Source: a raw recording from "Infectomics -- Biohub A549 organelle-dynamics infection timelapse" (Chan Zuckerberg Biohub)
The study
The archive films live A549 human lung adenocarcinoma cells carrying fluorescent organelle reporters, on a combined label-free and light-sheet microscope, either uninfected or given Zika or dengue virus.

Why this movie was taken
It is one field of many in a systematic collection, not chosen for what it shows, so it may be uneventful. With this marker there are 12 uninfected, 6 Zika and 12 dengue fields. Here dengue virus was given at MOI 5 (well C2). Top panel: fluorescence, green = G3BP1, a cytosolic protein that can gather in stress granules. A viral sensor (magenta) is listed, but this well shows only background there, so no channel reports which cells are infected. Bottom panel: label-free phase of the same field, one plane. 22 frames, 27.8 min apart, from 5 h to 14.73 h after infection (assuming the archive's stated time is the first frame); virus addition is not filmed. 0.190 µm per pixel. Fluorescence is a projection that may not span the whole cell depth, shown at gamma 0.7 with fixed contrast; the brightest parts can saturate. Bleaching, drift and focus are uncorrected. Fields of one well can overlap.

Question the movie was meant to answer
Do G3BP1 distribution and cell appearance change over these hours after dengue virus is added, and if so in which cells and when?

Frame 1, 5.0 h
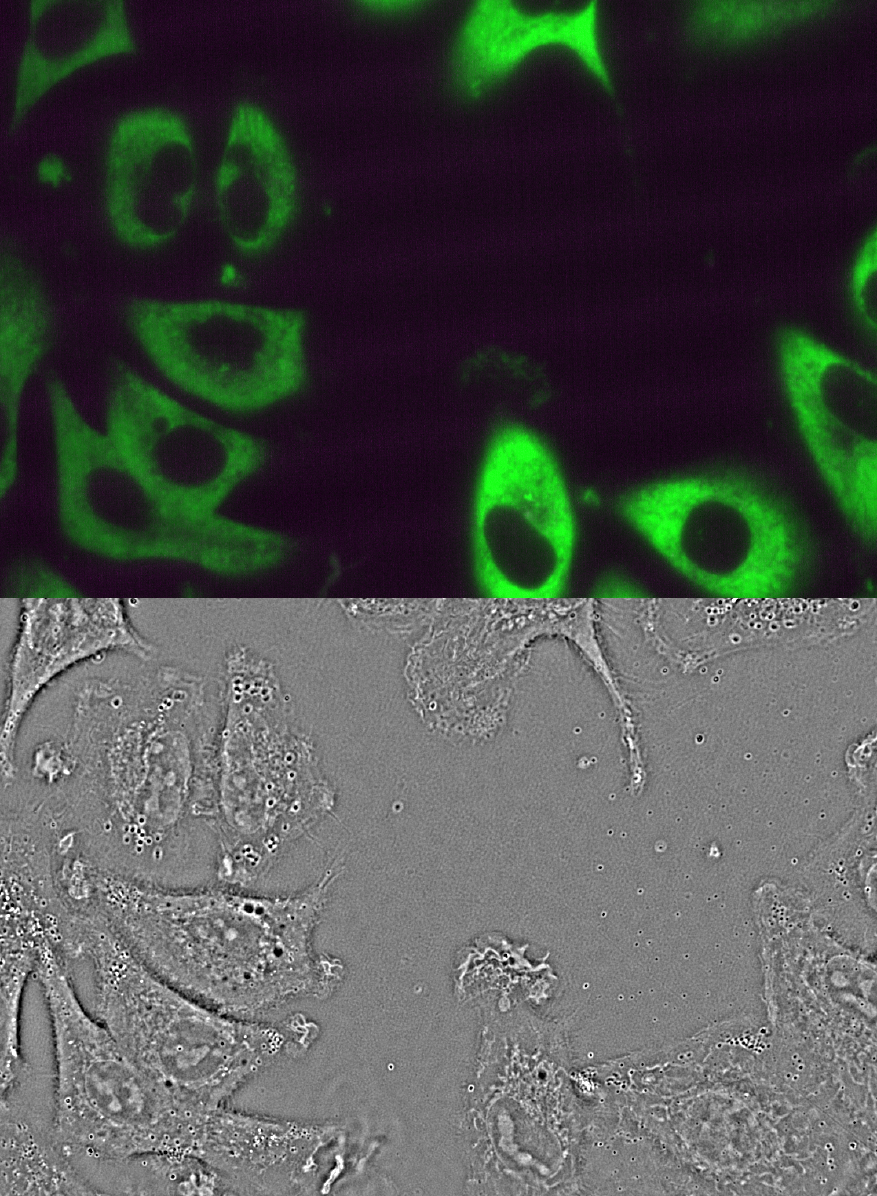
These are A549 lung epithelial cells 5 h after dengue virus was added, and their G3BP1 is still in its resting, dispersed state. G3BP1 is an RNA-binding protein. When translation initiation stalls, for example after PKR senses double-stranded RNA and eIF2α is phosphorylated, ribosome-free mRNAs are released, and G3BP1 binds them and condenses into stress granules. Dengue translates and copies its genome on ER membranes. In other work flaviviruses often blunt this response, and dengue's subgenomic RNA binds G3BP1, so infection need not produce granules.

Here G3BP1 fills the cytoplasm and is excluded from the nuclei, with no field of bright cytoplasmic granules in any cell. One strongly expressing cell beside the open space has a small bright speck next to its nucleus, too little to call a stress granule. Reporter level differs between cells, probably from uneven expression, so brightness does not identify infection. The cells look healthy: they are spread and attached, with clear nucleoli, refractile vesicles or lipid droplets around the nuclei, and thin lamellae too shallow to hold much G3BP1. Several extend ruffled edges into free substrate, a sign of active motility. Five hours is early in replication, and no marker shows which cells are infected.

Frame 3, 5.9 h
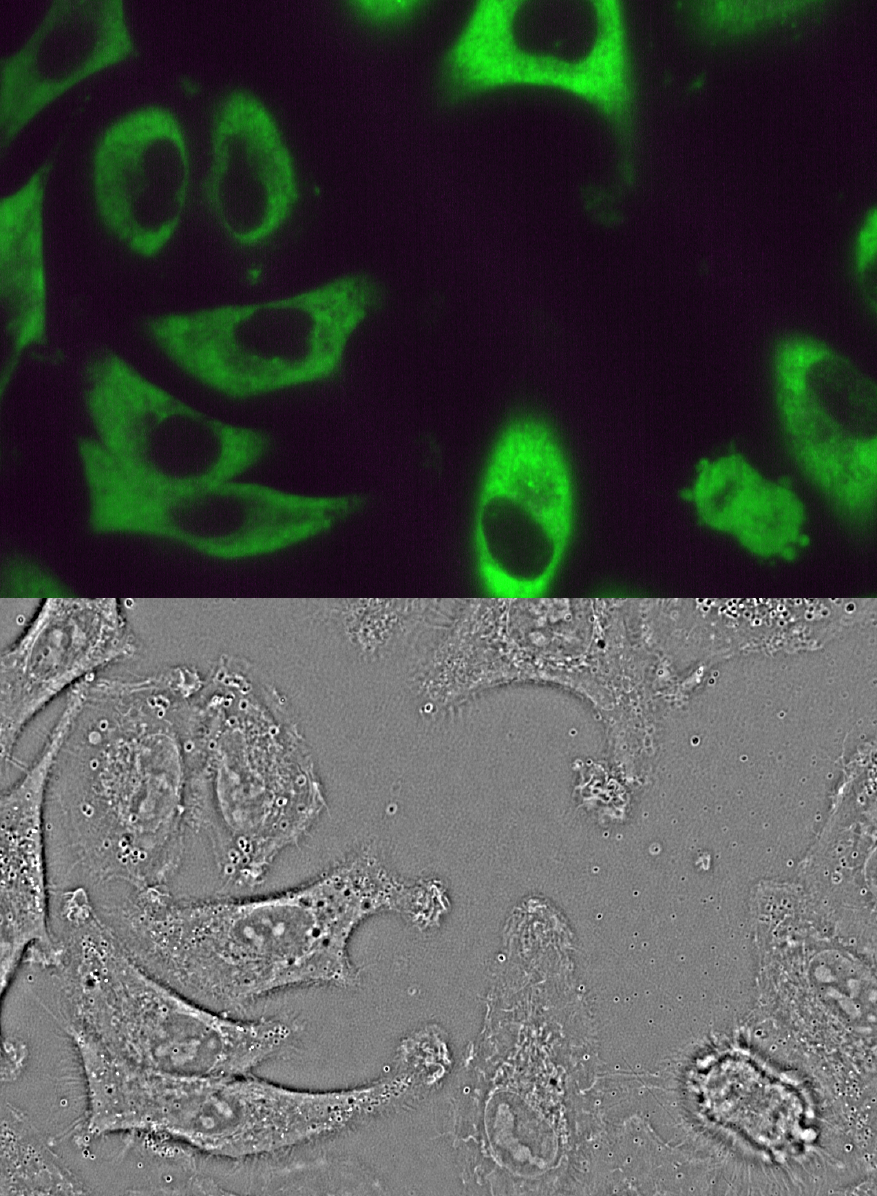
One cell at the lower right has entered mitosis and is probably now in anaphase or early cytokinesis. Half an hour into the interval it had pulled in its edges, leaving retraction fibres, and G3BP1 had flooded the formerly dark nuclear area, as expected when the nuclear envelope breaks down and cytosol mixes with nucleoplasm. Now it is compact and elongated with a slight waist, and blebs cluster mainly at its two ends. In other dividing cells, such polar blebs relieve cortical pressure as the actomyosin ring contracts. Apoptosis also causes rounding and blebbing, so two daughters reattaching would settle it. Its G3BP1 stays diffuse.

The neighbours remain in interphase with dispersed G3BP1 and no stress granules; the single speck beside the bright cell's nucleus has not multiplied. They are still migrating: two cells at left push ruffle-tipped processes into free space, and the upper cell has moved its nucleus into the field. Nothing here points to a viral effect.

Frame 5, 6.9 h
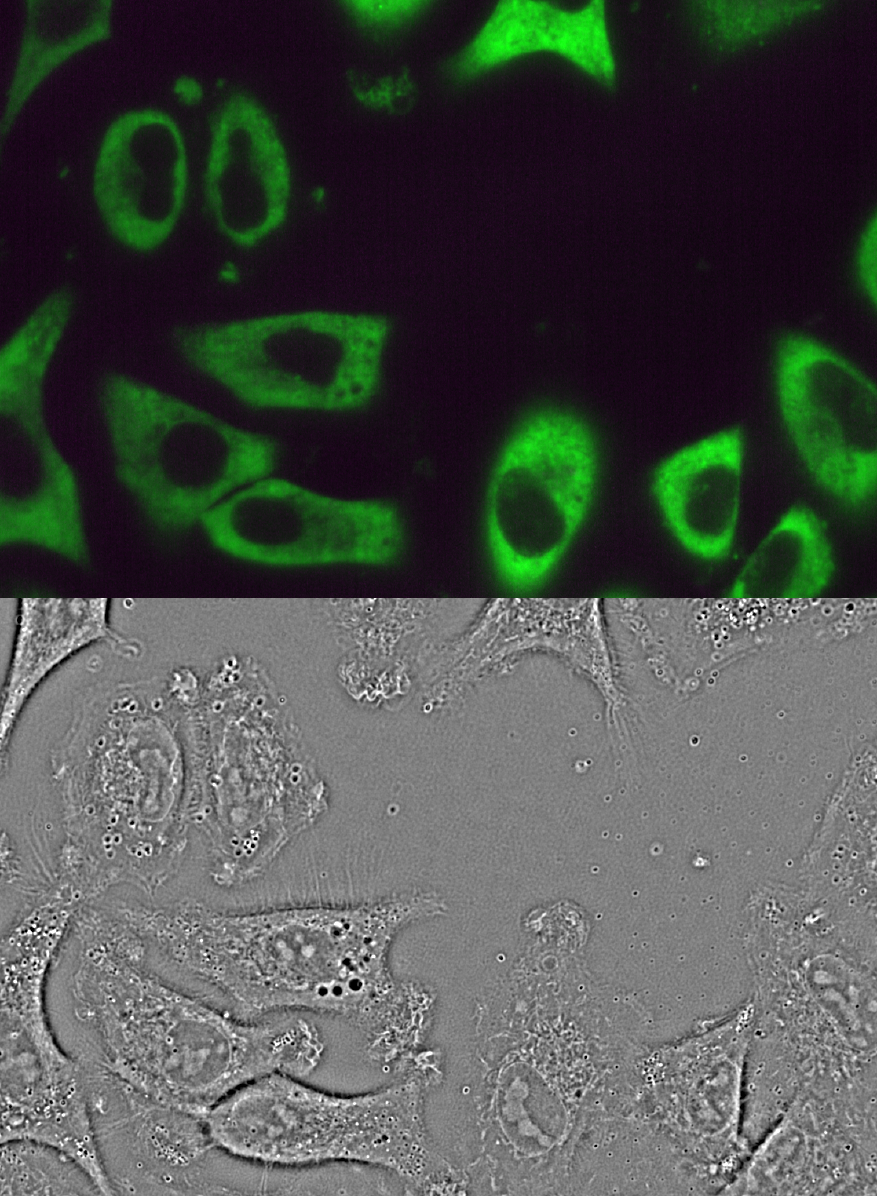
The rounded cell has completed a normal division, which settles the earlier question against apoptosis. By 6.4 h two daughters lie side by side, still blebbing, and G3BP1 is already excluded from their nuclei, showing that the nuclear envelopes have resealed around the chromatin. By 6.9 h the blebs are gone and both daughters have flattened and spread, as cortical tension falls and adhesions re-form. Their G3BP1 stays diffuse.

No stress granules have formed elsewhere. The bright cell's lone speck, still visible at 6.4 h, can no longer be seen; it dissolved or left focus. In the ruffling cell at left, vacuoles near the front have enlarged and cluster beside the nucleus, matching round gaps in G3BP1. They are optically less dense than cytoplasm, so they are probably fluid-filled macropinosomes that are fusing, rather than lipid droplets. Its lower neighbour has drawn in its rear and moved forward, while the upper cell has retracted its ruffled process, leaving fibres. Uninfected cells can do all of this.

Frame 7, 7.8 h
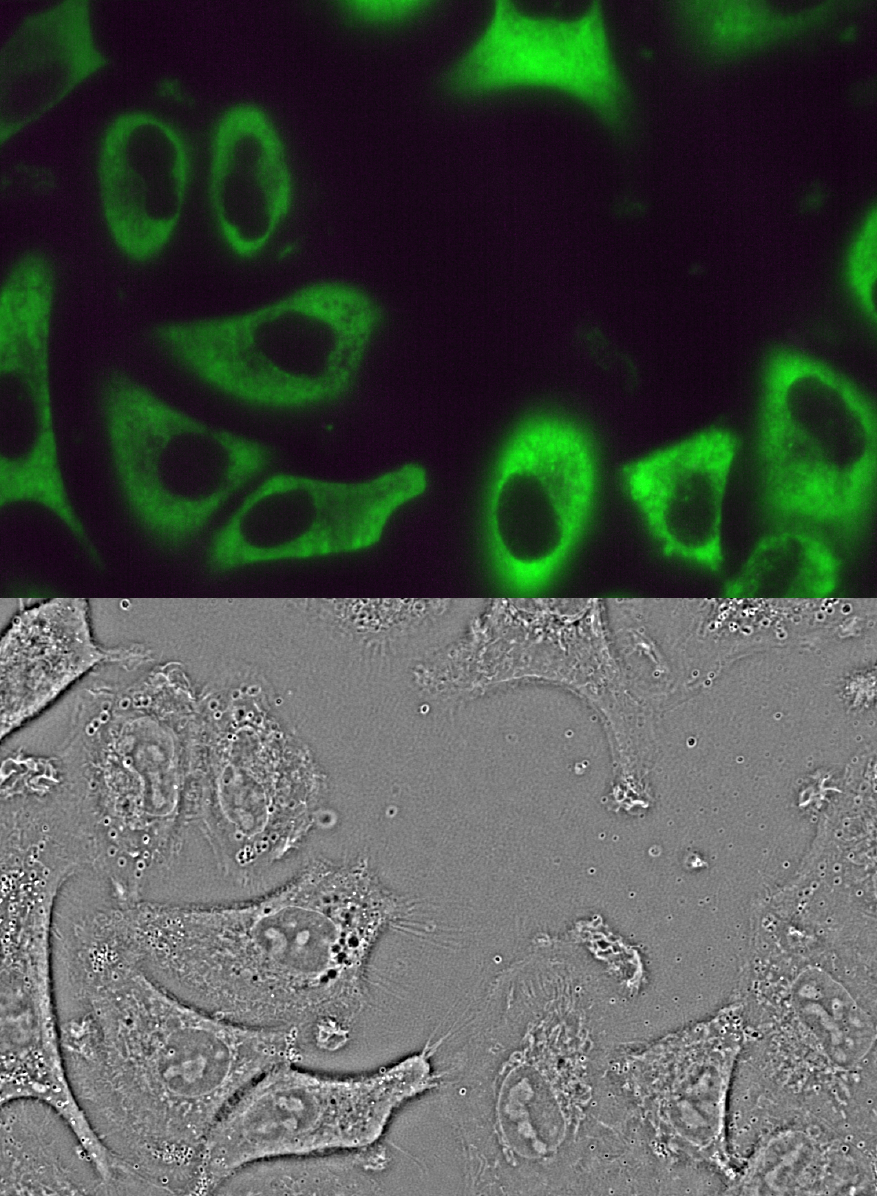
The cells are still governed by ordinary motility, and two migrating neighbours show what looks like contact inhibition of locomotion. By 7.3 h the vacuolated cell and the cell below it had drawn out pointed fronts whose tips met; by 7.8 h both had pulled back, leaving retraction fibres, the vacuolated cell with a broad front and the lower one with a blunt tip. In other cells, such contact shifts Rac and Rho activity so that protrusion stops and the edge contracts, though one encounter cannot exclude spontaneous retraction. The vacuoles are now smaller and packed against the nucleus, which fits macropinosomes moving inward and losing fluid.

The two daughters have become angular, and G3BP1 is patchier along their uneven margins. This is probably thicker, ruffling cytoplasm, since the patches are broad and soft-edged. The bright cell shows only a tiny faint speck or two. No cell has assembled a convincing set of stress granules, so no antiviral response is evident here, but that does not rule out infection.

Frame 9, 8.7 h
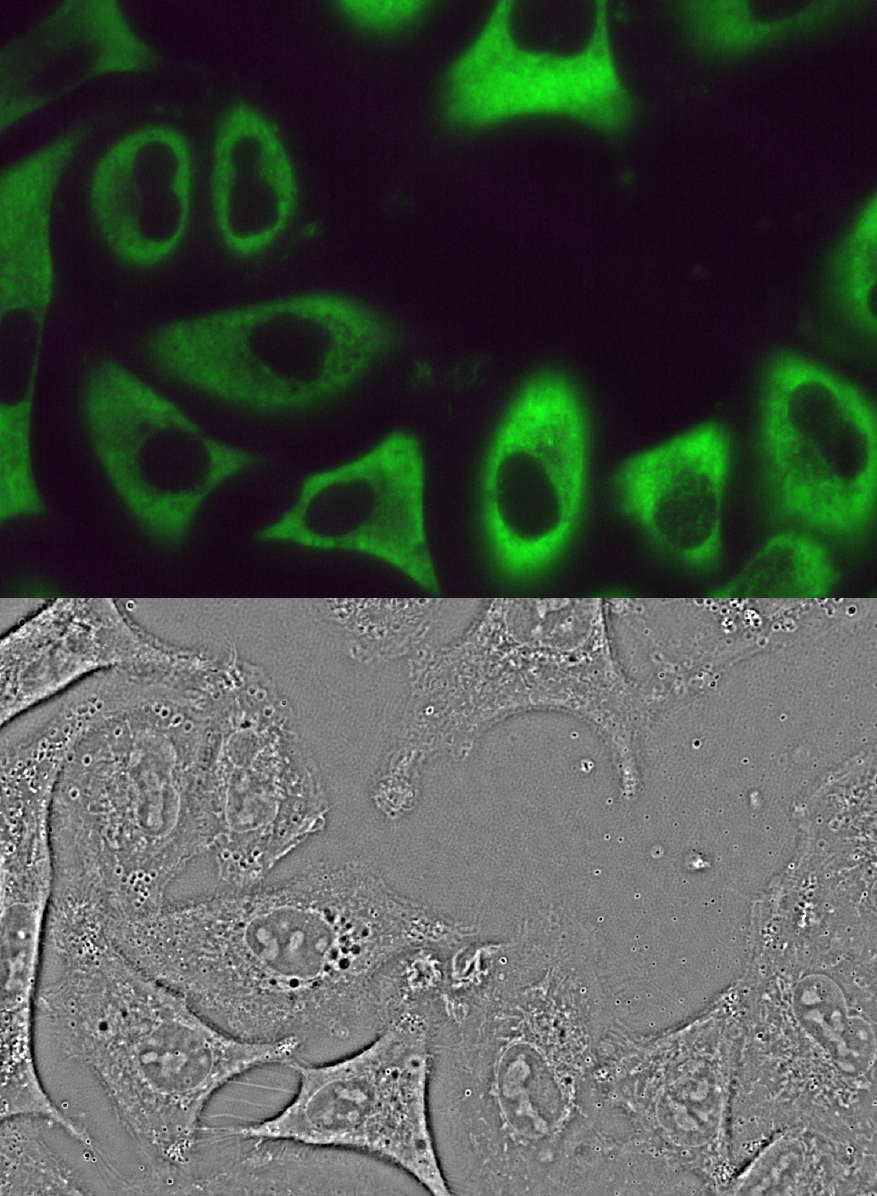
The lower of the two migrating cells has repolarised and peeled away from its left-hand neighbour. By 8.2 h its blunt front had become two corners and its rear had detached, leaving parallel retraction fibres strung across the gap; by 8.7 h it is triangular, pulled between competing protrusions. Round gaps in its G3BP1 at the new lower corner at 8.2 h, gone from there by 8.7 h, were probably short-lived macropinosomes. The new corner fits redirection after contact, but ruffled tips from this cell and its neighbours have converged again, so any contact inhibition is incomplete. The vacuolated cell has extended a tapered front while keeping its perinuclear vacuoles.

The upper cell has advanced on two arms joined by a concave edge, probably an actin arc under tension between adhesions. The daughters' margins are smoother, supporting ruffling rather than granules as the cause of their G3BP1 patches. The bright cell still has only a few faint specks, and G3BP1 remains dispersed elsewhere: no stress-granule response by 8.7 h.

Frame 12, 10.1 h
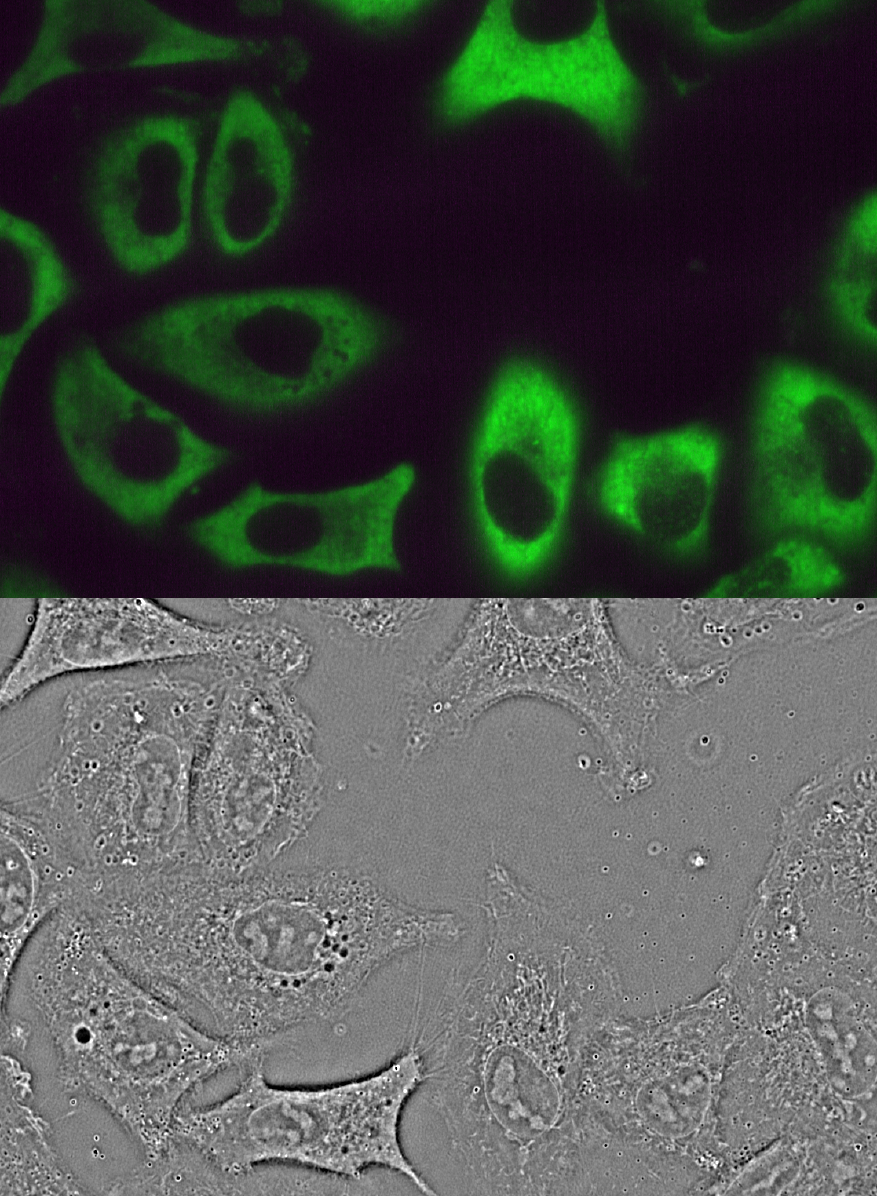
The cells are still remodelling their cytoskeleton, and G3BP1 stays dispersed, so there is no stress-granule response at 10 h. The lower migrating cell resolves its competing protrusions: by 9.6 h it stretched one corner into a long, thin process toward the bright cell, then by 10.1 h pulled it back to a blunt corner trailing retraction fibres. Loss of adhesion at the tip with actomyosin contraction probably drove this. The tall cell at the left edge drew in its long tail and shifted upward, and the bright cell put out a narrow protrusion into free space.

The lower-left cell gained a large, low-density vacuole by 9.6 h, matching a gap in G3BP1 at its margin. It persists at 10.1 h, though the gap is less distinct. It is probably another macropinosome, and not specific to infection. The neighbouring cell's perinuclear vacuoles also persist, so their clearance is slow. Soft G3BP1 unevenness in the right-hand cells still fits variable thickness.

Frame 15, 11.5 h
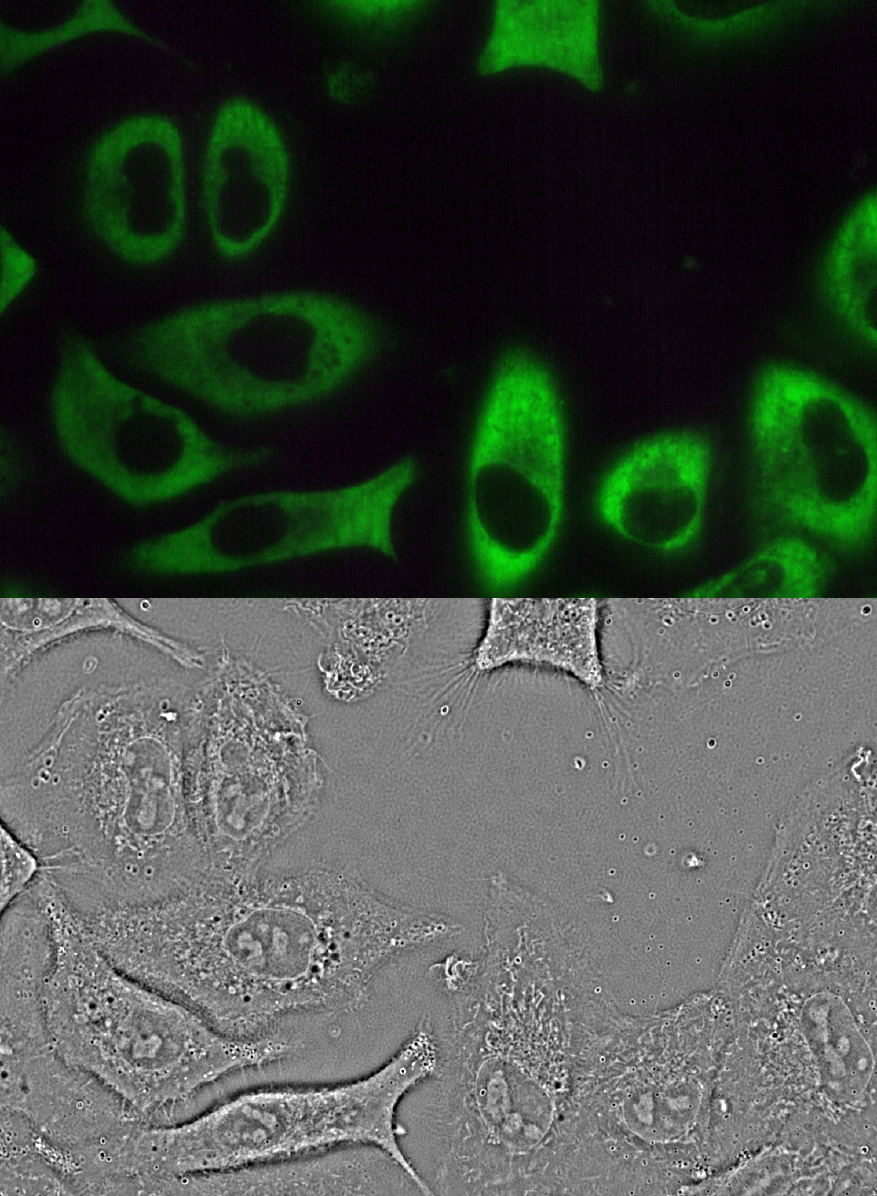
The upper cell has abruptly pulled in its two advancing arms and may be entering or passing through mitosis. The arms were still spread at 11.0 h, with part of the nucleus in view. By 11.5 h the cell is a compact, thicker block, fans of retraction fibres mark where the arms were anchored, and G3BP1 fills the cytoplasm evenly up to the field edge with no nuclear gap. Before the earlier division, the other cell likewise drew in its edges, left fibres and lost its nuclear gap. Simple actomyosin retraction that carried the nucleus out of view would look similar, and the sharp, still-anchored corners leave that open; a pair of daughters would settle it.

The left-edge cell shows ordinary retraction: it drew out a pointed process toward the vacuolated cell by 11.0 h, then withdrew it, leaving short fibres. The lower-left cell's large vacuole shrank from about 6 µm² at 10.1 h to 3 µm² at 11.0 h and has almost gone by 11.5 h, and the G3BP1 gap closed with it, which supports a macropinosome losing fluid. The neighbour's perinuclear vacuoles persist.

G3BP1 remains diffuse even in the contracting cells, and the bright cell's faint specks have not multiplied, so no stress-granule response is visible by 11.5 h.

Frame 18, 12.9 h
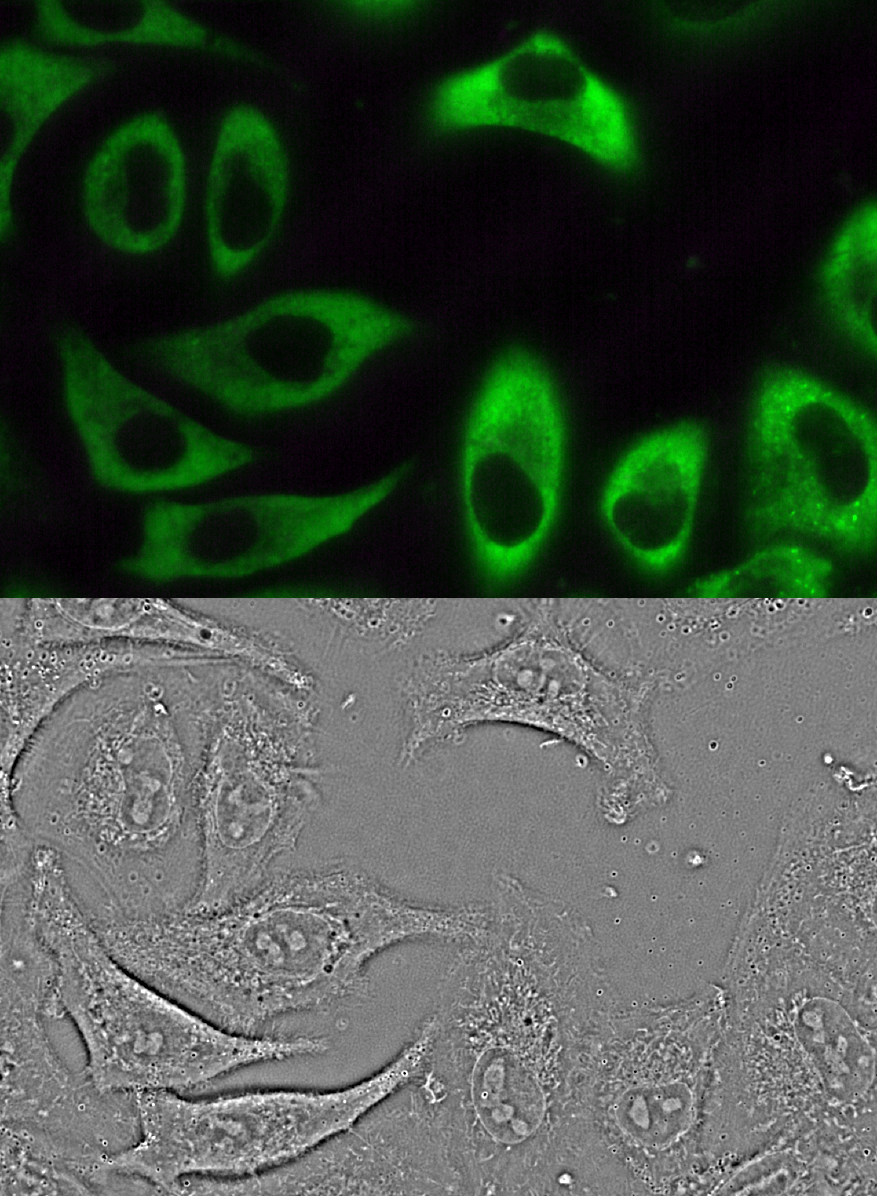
Two adjoining cells at the right edge of the group have begun to condense G3BP1 into small granules, the first plausible stress-granule response in this field. The lower one, cut by the field edge, is a daughter of the first division; it shows about ten bright dots by 12.4 h and keeps several at 12.9 h. By 12.9 h its upper neighbour, smooth half an hour earlier, has many discrete puncta across its cytoplasm, unlike its earlier soft patches. Both cells stay spread. Stalled translation initiation, perhaps through PKR sensing dengue RNA, would explain this, but no marker shows infection, and another stress is possible. The sister daughter and other neighbours under the same light keep G3BP1 diffuse, so any trigger acts cell by cell; persistence would strengthen this reading.

The upper cell's contraction proves to have been a division. At 11.9 h a thin bridge with a dense midbody ties it to a sister at the field edge, and its small new nucleus, about 60 µm² in section, already excludes G3BP1. By 12.4 h the nucleus covers about 140 µm² as it re-expands, and the cell respreads on two arms with G3BP1 still diffuse. The lower migrating cell resolves its forked front into one taper, and the vacuolated cell reaches the bright cell as its G3BP1 gaps fade.

